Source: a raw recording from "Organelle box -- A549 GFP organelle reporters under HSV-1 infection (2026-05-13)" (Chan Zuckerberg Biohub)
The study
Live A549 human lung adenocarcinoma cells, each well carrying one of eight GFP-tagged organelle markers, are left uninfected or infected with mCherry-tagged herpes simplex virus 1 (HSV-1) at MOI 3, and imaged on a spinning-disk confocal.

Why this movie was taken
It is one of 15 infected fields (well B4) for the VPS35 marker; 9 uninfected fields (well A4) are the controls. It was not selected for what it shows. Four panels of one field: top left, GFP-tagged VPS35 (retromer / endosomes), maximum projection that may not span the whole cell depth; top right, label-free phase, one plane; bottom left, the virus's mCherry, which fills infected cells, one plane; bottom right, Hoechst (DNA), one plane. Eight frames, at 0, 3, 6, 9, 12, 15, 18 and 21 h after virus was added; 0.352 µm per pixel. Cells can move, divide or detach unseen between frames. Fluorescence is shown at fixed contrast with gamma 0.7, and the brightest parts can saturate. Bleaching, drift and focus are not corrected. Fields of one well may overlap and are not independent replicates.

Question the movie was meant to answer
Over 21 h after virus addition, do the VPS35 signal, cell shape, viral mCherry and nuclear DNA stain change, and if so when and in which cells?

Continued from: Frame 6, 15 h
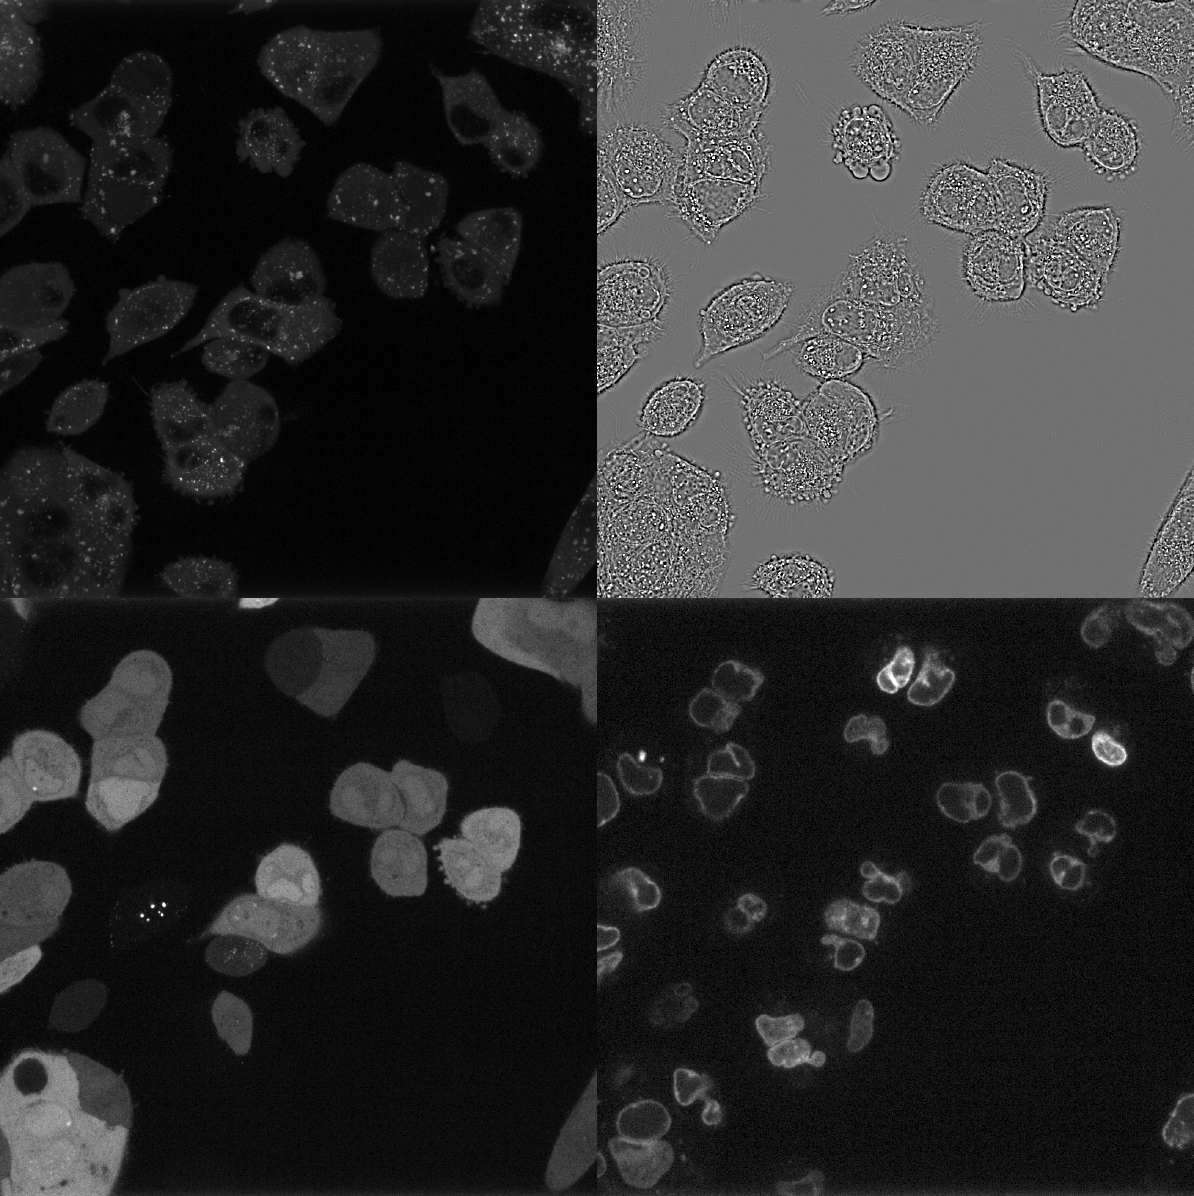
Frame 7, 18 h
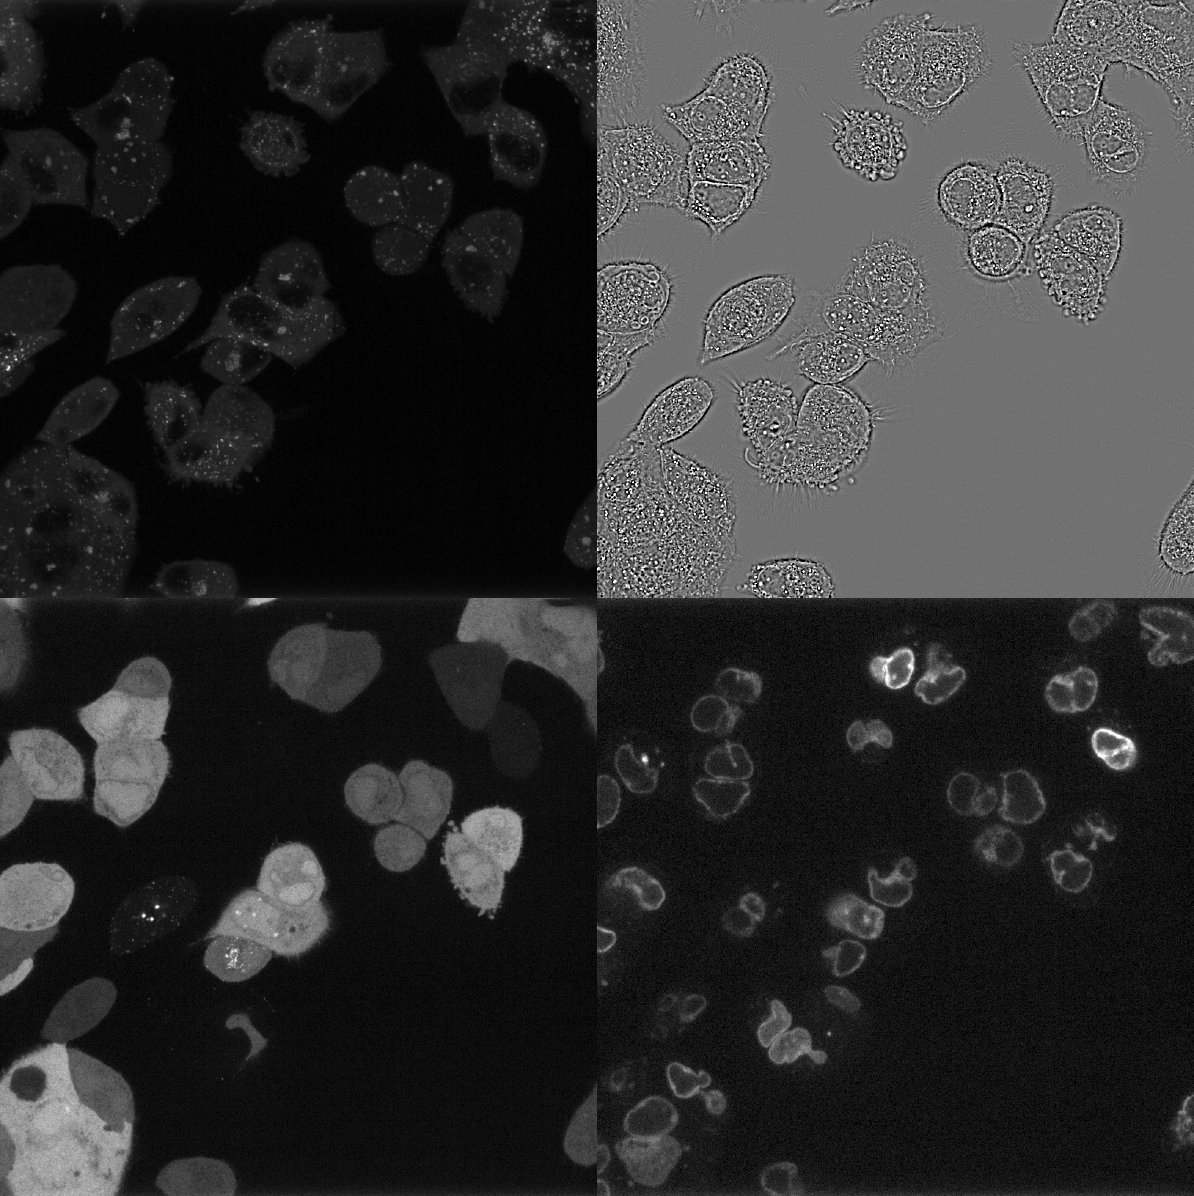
Viral expression keeps recruiting the last A549 cells while those infected earlier deteriorate. One cell at the bottom edge, nearly dark at 15 h, now fills with mCherry, and the two neighbours at the upper right carry faint reporter. The one with the brighter DNA now has chromatin drawn into a rim and septa around hollows, as its neighbour did at 15 h. In the upper pair, the later starter now exceeds its partner, so a late start does not mean weak expression. Two cells of the lower cluster keep filled nuclei and remain dark, while the positive cell among them has dwindled to a sliver, probably dying or being engulfed.

The right-hand trio has rounded further, probably from cytoskeletal and adhesion loss. In the brightest cell beside it, the DNA rim has become ragged strands, perhaps chromatin breakdown, though focus could contribute.

Below the central cluster, mCherry specks have gathered beside the nucleus and intermix with a VPS35 clump. This could be reporter trapped in endolysosomes or virus gathering on endosomal membranes; HSV-1 is known to take its envelope from recycling endocytic membranes (PMC8262985). The dark blebbing cell still holds VPS35 puncta and has become spiky, weakening the earlier suggestion of death. VPS35 continues to fade in positive and dark cells alike, with fewer, larger clumps in the upper-left group and the trio.

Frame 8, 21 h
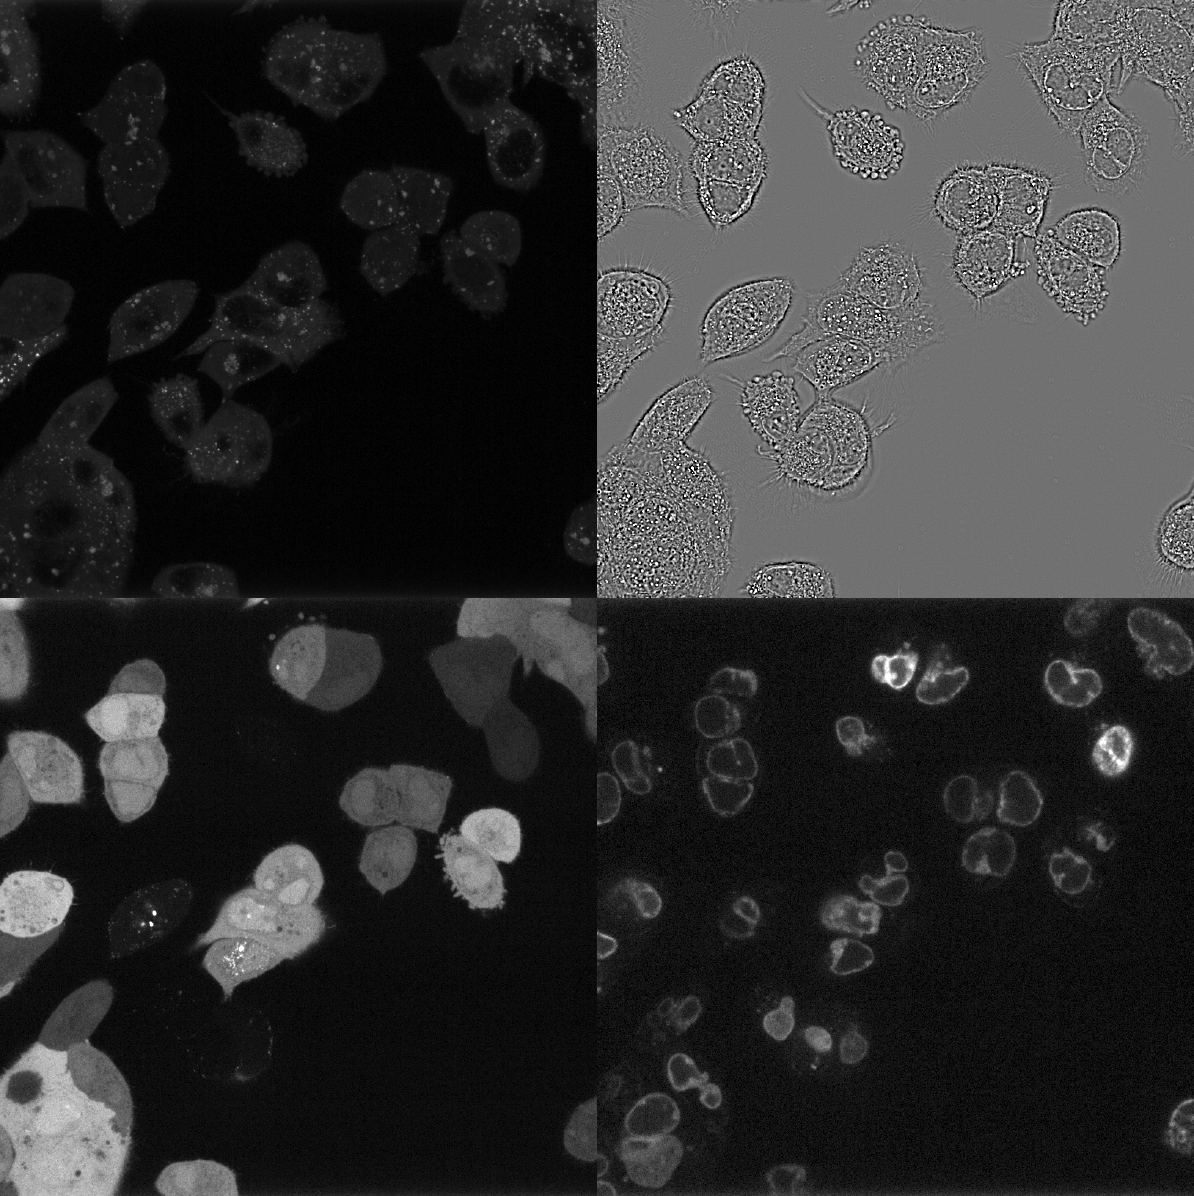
Viral expression is now maturing in infected cells more than recruiting new ones. Both neighbours at the upper right have gained some mCherry, and the hollow in the more weakly stained nucleus, first seen at 15 h, is now a wide space inside an open chromatin rim.

The trio has become angular and partly respread, so its earlier rounding was not terminal detachment. Its lowest cell again shows the nuclear rim visible before it rounded, so the clumped look at 18 h may have been a different optical section through a rounded nucleus. Damage is advancing elsewhere: the left-edge cell is brighter and its mCherry-excluding vacuoles have increased, while the upper pair's stronger partner has positive blebs beside it, possibly shed.

The lower cluster stays reporter-dark as its cells contract and their filled nuclei become more compact. The positive sliver there has vanished, leaving faint specks around one cell, perhaps after rupture or uptake. The dark blebbing cell has elongated and grown a tail, so it is probably still alive.

VPS35 puncta persist in many positive cells, but mean signal per cell area is now less than half its starting level, and dark cells have dimmed too. Uninfected fields lose only about a fifth to a quarter and keep many small puncta. Infected cells often hold a few large clumps instead, so endosomal retromer is reduced and reorganised, not absent.

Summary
VPS35 retromer sorts endosomal cargo in these A549 cells while HSV-1 takes over their nuclei. At 0 to 3 h the islands are largely intact, and one mitotic cell apparently divides. mCherry first appears in a few cells at 6 h, reaches most of the field by 12 h and recruits stragglers through 21 h. Initial-inoculum differences probably dominate early on, while spread could add to the later recruitment.

In many cells, nuclear stain shifts from a textured fill to rims and septa around hollows, most clearly from 9 to 15 h. Expanding replication compartments probably displace the chromatin. The islands separate from 6 h. The right-hand trio rounds at 15 to 18 h and then partly respreads, while other cells develop vacuoles or blebs. One positive cell in the lower cluster dwindles from 15 h and is gone by 21 h. VPS35 fades throughout, and by 15 to 21 h several positive cells hold a few large clumps in place of many small puncta.

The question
Yes, all four change. mCherry rises from 6 h in a few cells to roughly three-quarters of measured nuclei by 12 h. Nuclear redistribution is also clear: the left-edge cell becomes rimmed as its reporter appears between 9 and 12 h, several 15 h recruits follow, and uninfected nuclei stay filled. Rims sometimes precede mCherry, whereas several dark cells of the lower cluster keep filled nuclei at 21 h.

Cells contract and separate from 6 h, so their coverage of the field falls from about 64% to 42%, while three uninfected fields spread to 79 to 99%. Dark cells contract too, so shape is not specific to reporter expression.

VPS35 signal per cell area falls 57%, and by 55 to 61% in two other infected fields, against 19 to 26% in the uninfected ones, so bleaching alone is an unlikely explanation. The extra loss is visible by 6 h and includes reporter-dark cells. HSV-1 host shutoff (PMC7925104) could lower VPS35 supply, in dark cells too if they are infected. Only one well of each condition was compared, and cell shape and projection depth affect brightness, so the cause is open.

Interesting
1. The lower-left mass has uniform mCherry around several nuclei, with sharp steps to dimmer neighbours (12 to 21 h). Virus-driven fusion could pool the cytoplasm. Confidence is moderate, since overlap could mimic it. A membrane dye with z-stacks, or mixing differently labelled cells, would test it.

2. A nearly dark cell divides into two by 9 h, yet is one binucleate spindle cell at 12 h, and bright mCherry specks lie over its nuclei from 12 to 21 h as they hollow. Viral protein may assemble into nuclear foci while cytoplasmic reporter stays low. In the cell below the central cluster, specks instead gather beside the nucleus with a VPS35 clump by 18 h, perhaps on endolysosomes or assembly membranes. Confidence is moderate for nuclear position, low for identity. Capsid and ICP4 staining, with LAMP1 co-imaging, would separate these.

3. The apparent daughters of the cell in mitosis at 0 h are among the first positive cells at 6 h, one brighter than the other, but look more alike by 12 h. In other cells, those infected soon after mitosis start viral expression more often (PMC5676043), and uneven inheritance could set the timing. Confidence is low because this is one pair. Tracking many divisions with a cell-cycle reporter and labelled viral genomes would test it.

